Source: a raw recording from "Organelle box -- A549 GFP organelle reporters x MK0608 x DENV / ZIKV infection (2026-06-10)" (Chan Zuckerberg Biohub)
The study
Live human A549 lung adenocarcinoma cells carry one GFP organelle marker and one mCherry virus reporter. With this marker, wells were uninfected or given dengue virus, with the antiviral MK-0608 (30 uM, blocks viral genome replication) or its solvent DMSO.

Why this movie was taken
It is one of 11 fields of infected, vehicle-treated cells, part of a collection comparing infection and drug arms; it was not chosen for what it shows. Top left: GFP-tagged G3BP1, a stress granule marker. Top right: label-free phase, one plane. Bottom left: mCherry pAL40, a dengue infection sensor; from general knowledge, such sensors are anchored in the endoplasmic reticulum and move into the nucleus when cut by the viral protease. Bottom right: merge, GFP green, mCherry magenta. There are four frames, at 0, 6, 12 and 18 h after the first; filming began a few hours after virus was added, dose not given. Scale 0.352 µm per pixel. Spinning-disk confocal; GFP is a maximum projection that may not span the whole cell depth. Gamma is 0.7, contrast is fixed and bright parts can saturate. No correction was added for bleaching, drift or focus. Cells can move, divide or detach unseen between frames.

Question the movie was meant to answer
Do the distribution and brightness of G3BP1 and of the sensor change over 18 h in these cells, and in which cells?

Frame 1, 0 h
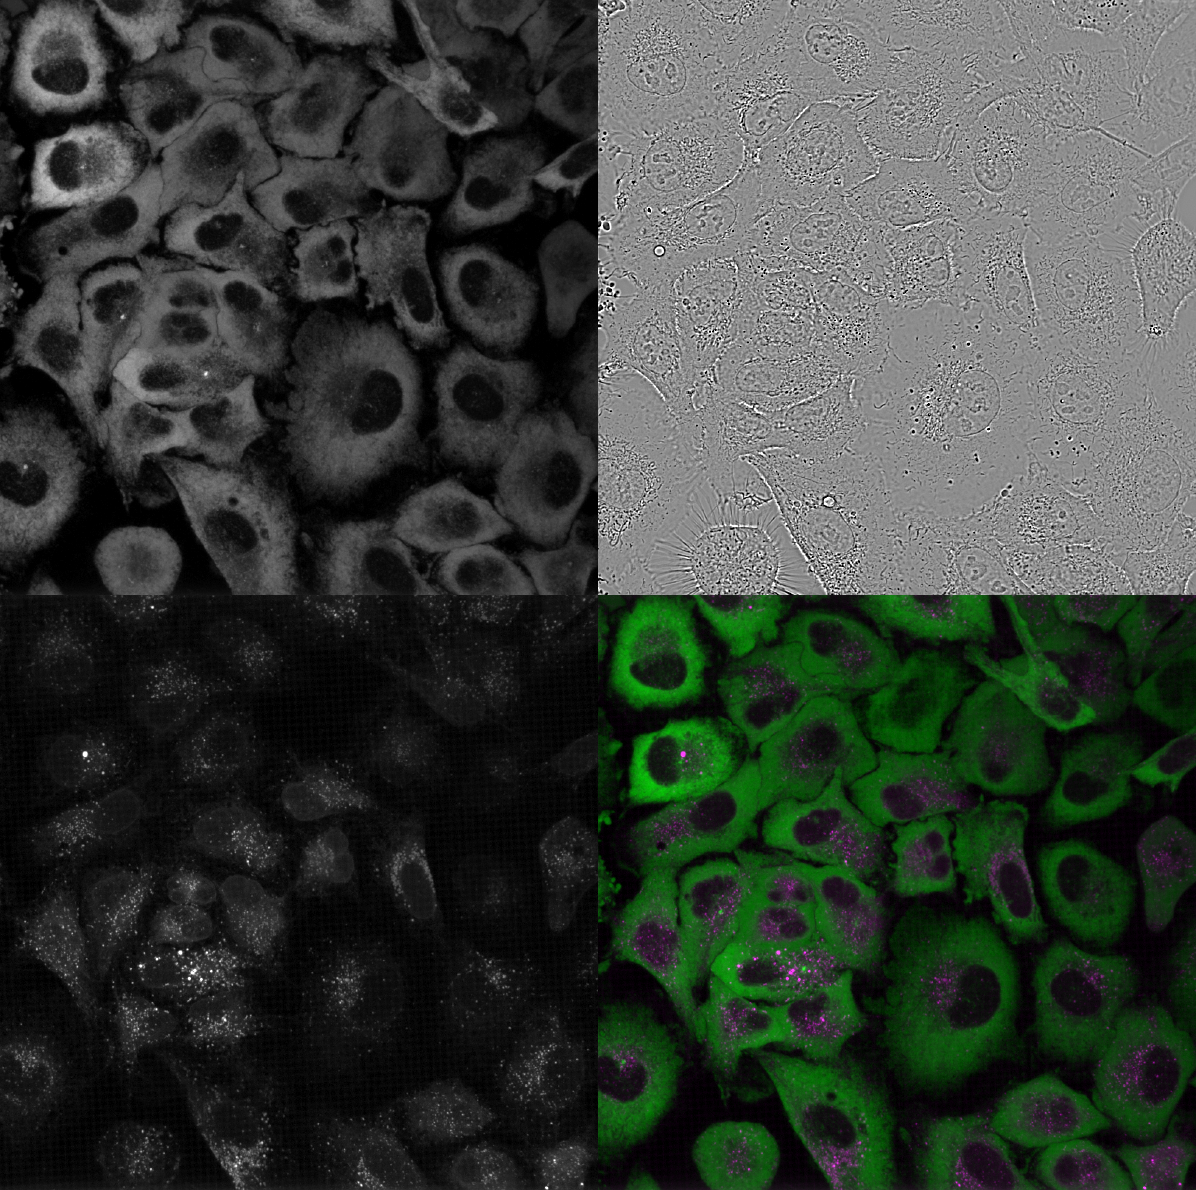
These A549 lung epithelial cells have been exposed to dengue virus, whose RNA genome is translated and copied at the endoplasmic reticulum. The viral protease NS2B-NS3 cuts the viral polyprotein there, and it should also release the sensor's mCherry to enter the nucleus, so nuclear mCherry would mark cells making active protease. G3BP1 is an RNA-binding protein, normally dispersed in the cytosol. When stress stalls translation, for example through the RNA-sensing kinase PKR, it condenses with untranslated mRNA into stress granules, although flaviviruses are known to limit this response. DMSO leaves replication unblocked, so the movie tests which cells show either change.

At this point the cells look unstressed, with little sign of protease activity. G3BP1 fills the cytoplasm evenly and is excluded from nuclei, at levels that differ between cells; a few cells carry one or two bright foci, as uninfected cells of this line also do, so they are not a dengue response. The sensor forms perinuclear specks, probably ER-derived aggregates or lysosomal material, over a faint haze with rims around nuclei, as expected for ER. Nuclei are on average no brighter than the cytoplasm beside them, the same balance as in uninfected cells, so the faint haze over some nuclei in the crowded cluster is no evidence of cleavage. Most cells are flat and spread; two compact cells, ringed by retraction fibres, have partly withdrawn from the substrate and may be rounding for division.

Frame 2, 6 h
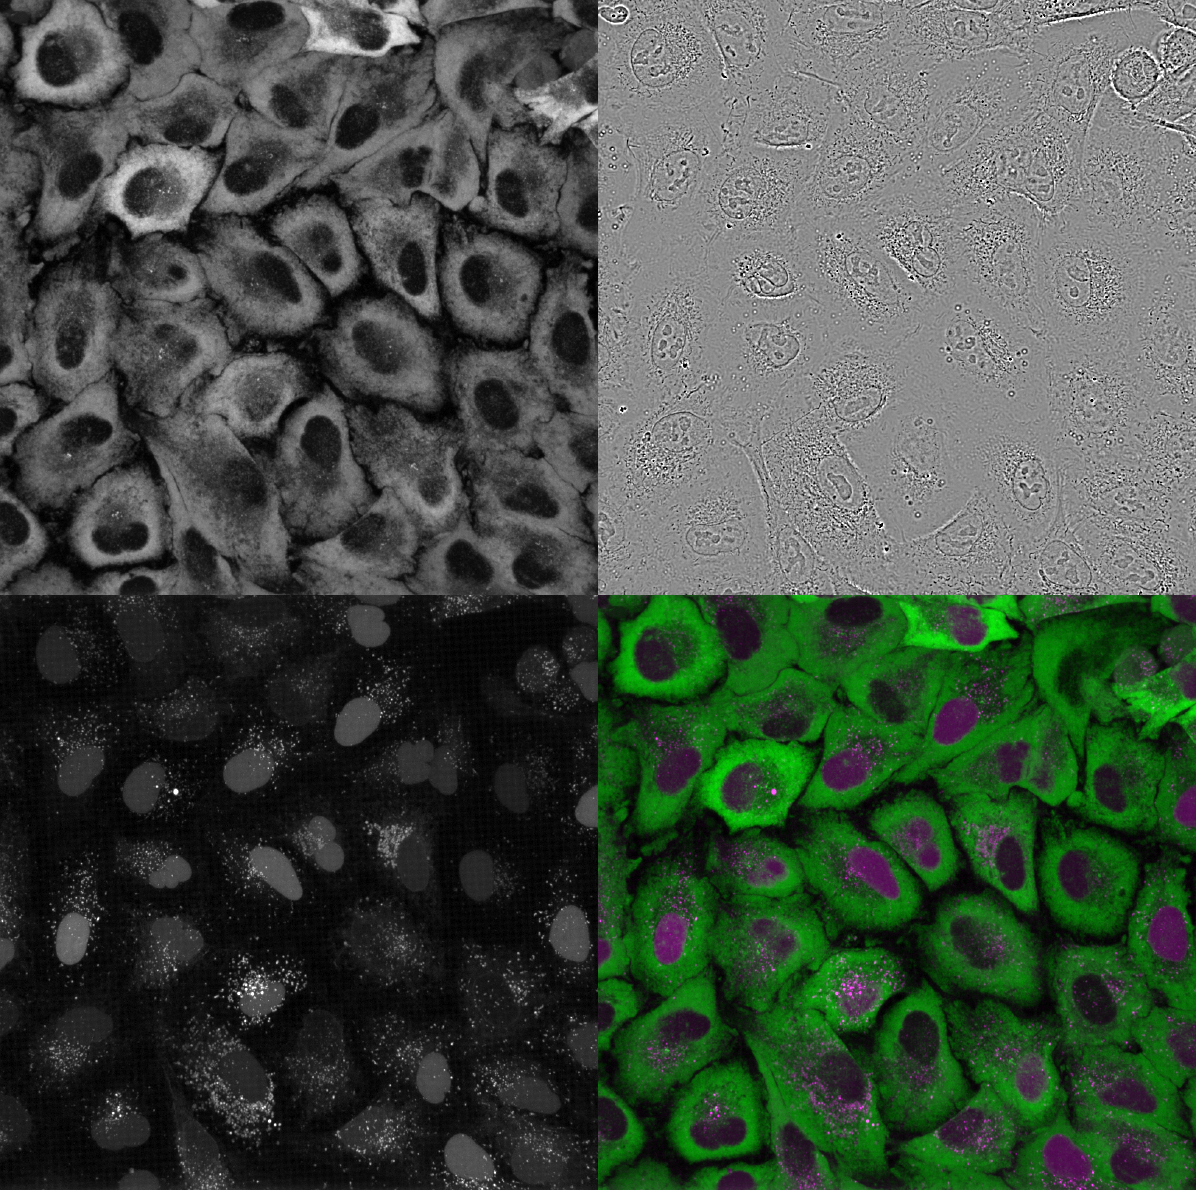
Dengue protease has probably become active in many of these cells. The sensor's mCherry now fills a large share of the nuclei, which are brighter than their own cytoplasm, while the faint ER haze around nuclei has dropped by about a third. Signal has thus moved from an ER pool to nuclei, as cleavage and import predict and higher sensor expression alone does not. Uninfected cells in two companion fields show neither change over the same time, which argues against protease-independent leakage. One cell, recognisable by its high G3BP1 and single large mCherry aggregate, has gone from a dark nucleus to a moderately filled one.

Nuclear signal ranges from strong to barely detectable between neighbours, probably reflecting differences in virus entry, replication timing and sensor level; dim nuclei need not mean uninfected cells.

G3BP1 remains dispersed in the cytoplasm, with only sparse small foci. Viral protein is thus apparently being made without widespread stress granules, consistent with flaviviral suppression or too weak a stress signal. Most cells remain spread, and the crowded cluster has loosened as cells moved; two rounded cells at the edge could be dividing or detaching.

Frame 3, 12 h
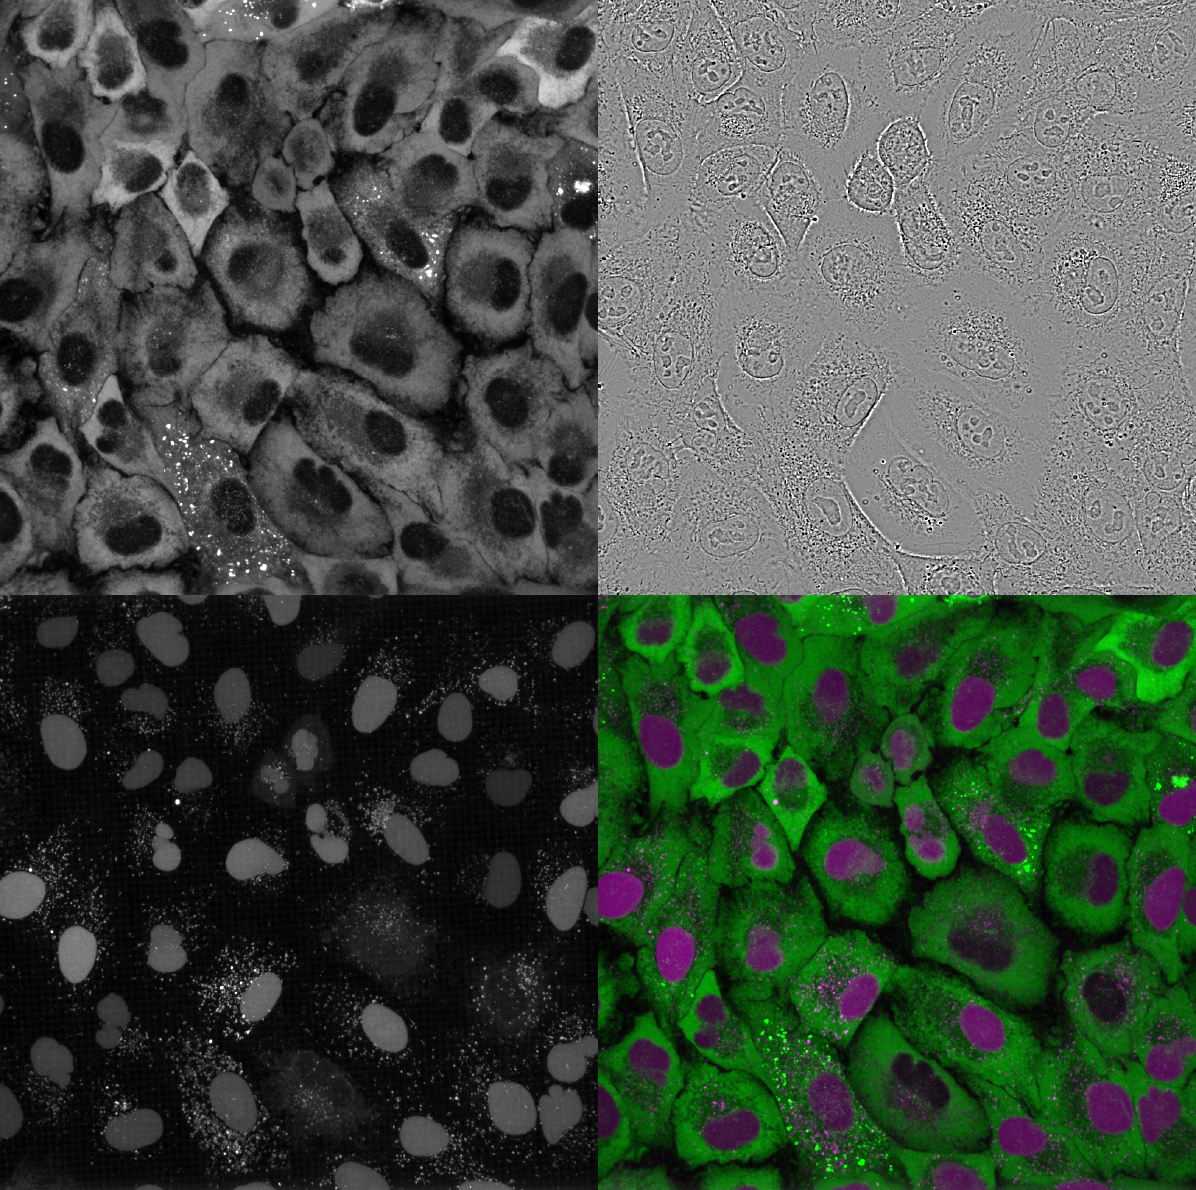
Granules resembling stress granules have now assembled in a minority of cells, while protease reporting has spread to most. G3BP1 has condensed into many bright cytoplasmic foci, typically 1 to 2 µm across, in one large cell and one smaller cell about 110 µm away, and in a few cells at the field edges, one of which holds a much larger clump. The foci do not coincide with the sensor's specks, so they are not sensor aggregates or bleed-through.

The two well-framed granule cells, probably followed correctly, had partly filled nuclei at 6 h, at roughly 40% of their present level, with G3BP1 still dispersed. Sensor release thus began before granules were visible in both. Double-stranded viral RNA may have activated PKR there, stalling translation. RNase L is another candidate: in A549 cells, double-stranded RNA that activates it produces small round G3BP1 bodies independently of PKR (PMC7008361), and G3BP1 alone cannot tell the two apart. Yet most cells with bright nuclei keep G3BP1 dispersed, so sensor cleavage does not predict granules. Viral suppression is thus probably incomplete, or granules are transient and missed by 6 h sampling.

A few cells still have dark nuclei and no granules: uninfected, delayed or weakly expressing. Two small adjoining cells with sensor haze in the cytoplasm as well as the nucleus may be recent daughters; there is no widespread cell loss.

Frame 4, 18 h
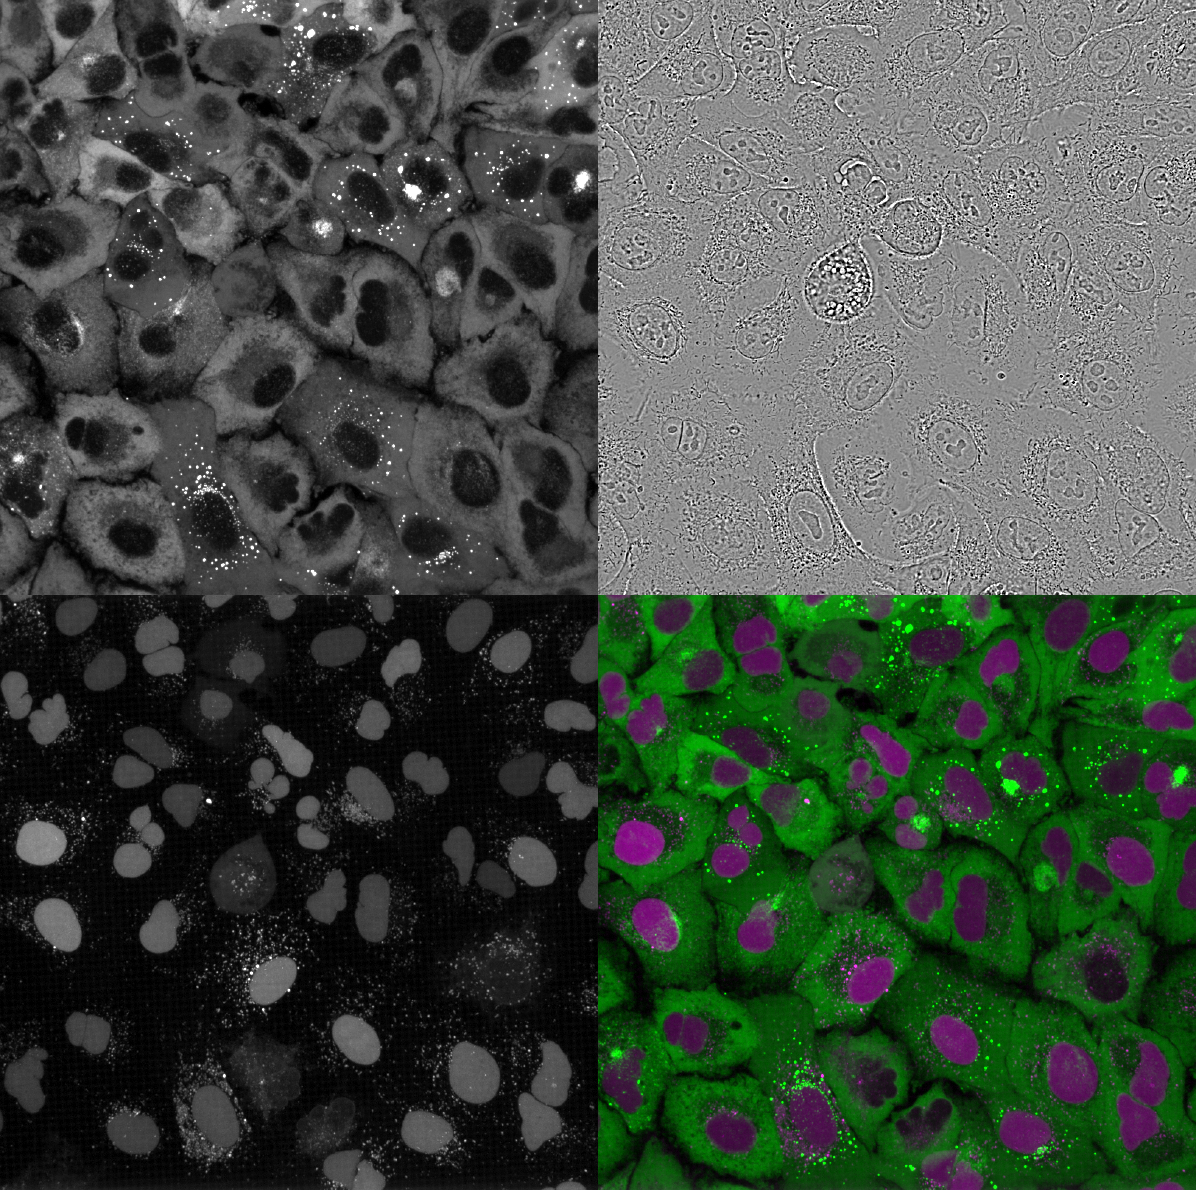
G3BP1 granules have spread to more cells and are present again where they had formed, so a growing minority of the infected cells is showing an RNA-sensing or stress response. About fourteen cells now carry scattered bright G3BP1 foci. At least two, including a large cell in the lower centre, already had filled nuclei at 12 h but dispersed G3BP1; in these, protease reporting preceded condensation. Granules may thus need viral RNA to accumulate until PKR escapes suppression, or until RNase L is activated. Granules are not a readout of translation here: dengue can repress host translation in A549 cells, and in Huh7 cells it does so without stress granules (PMC5225315). The two earlier granule cells still have foci, in the large one now crowded around the nucleus, although 6 h sampling cannot exclude disassembly and re-formation. Several cells hold much larger clumps, perhaps coalesced granules.

Many cells with bright nuclei still lack granules, and a few dark-nucleus cells still show neither change. The suspected daughters have probably respread as neighbours, with partial nuclear signal. One rounded, vesicle-filled cell has sensor fluorescence throughout its body instead of a distinct filled nucleus, so its nuclear barrier has probably failed or its nucleus broken down; with blebs nearby this suggests local injury, but the sheet remains largely intact.

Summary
Dengue virus translates and copies its RNA genome at the ER, where its protease cuts the viral polyprotein and should also free the mCherry sensor to enter the nucleus. Host cells can answer viral RNA by stalling translation, often through PKR, and G3BP1 then condenses with idle mRNA into stress granules. At 0 h nearly all nuclei lacked clear sensor signal and G3BP1 was dispersed. By 6 h many nuclei had filled, to very different degrees, as the ER haze faded, while G3BP1 stayed dispersed. By 12 h most nuclei were filled and a few cells carried many G3BP1 foci; the two best-framed ones had partly filled nuclei at 6 h. By 18 h about fourteen cells had foci, including at least two with filled nuclei but dispersed G3BP1 at 12 h. Protease reporting thus generally ran ahead of condensation, as expected if viral RNA must accumulate, or viral suppression must fail, before granules form. PKR, RNase L and translation were not measured; dengue can repress host translation without granules (PMC5225315), and RNase L can make G3BP1 bodies independently of PKR (PMC7008361). Most cells stayed attached.

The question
Largely answered. The sensor relocates to nuclei in most cells, and these nuclei brighten, mainly between 0 and 12 h (compare 0, 6 and 12 h), while perinuclear sensor haze falls to about a quarter by 18 h. G3BP1 changes in distribution in a minority, from dispersed to focal (12 and 18 h); the foci are bright, but overall cytoplasmic brightness shows no lasting shift: it rises by 6 h and then declines, and uninfected fields also decline. Granule cells have sensor-filled nuclei, yet most filled cells lack granules at the sampled times. A few cells show neither change. In two uninfected fields of one well, nuclei stay at cytoplasmic level and granule-type cells are absent or isolated, so both changes go with infection. In two MK-0608 fields of one well, nuclei fill mostly between 6 and 18 h, later than here, and only an occasional cell shows granules. Replication thus probably speeds sensor release and favours granules, although the drug does not prevent protease activity; one well per arm cannot settle this. Six-hour sampling misses transient granules and leaves some identities uncertain.

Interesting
1. Many nuclei are lobed or split into several bodies at 18 h, with some examples earlier. Uninfected cells show the same shapes, strikingly, from the first frame, so infection need not be the cause; the line itself, crowding or failed mitosis are likelier. Imaging histone and lamin markers every few minutes would show whether they arise at division.

2. Some cells at 18 h hold a hazy or irregular G3BP1 mass beside or within a nuclear cleft, unlike the scattered round foci. It may be coalesced granules, an aggresome, or G3BP1 near replication sites; I am moderately sure it is a distinct form. Staining for eIF3, polyA RNA, p62 and double-stranded RNA, plus cycloheximide, which dissolves canonical granules, would test this. RNase L-knockout cells would show whether the round foci are RNase L-dependent bodies.

3. A few cells keep dark nuclei and a faint cytoplasmic sensor haze at 12 and 18 h beside filled neighbours, so weak expression is not the whole explanation. They look like uninfected cells, retaining the ER haze that filled cells have lost. They may have escaped infection or be protected by interferon; this is a guess. Viral RNA FISH with ISG staining, and JAK inhibition, would tell.

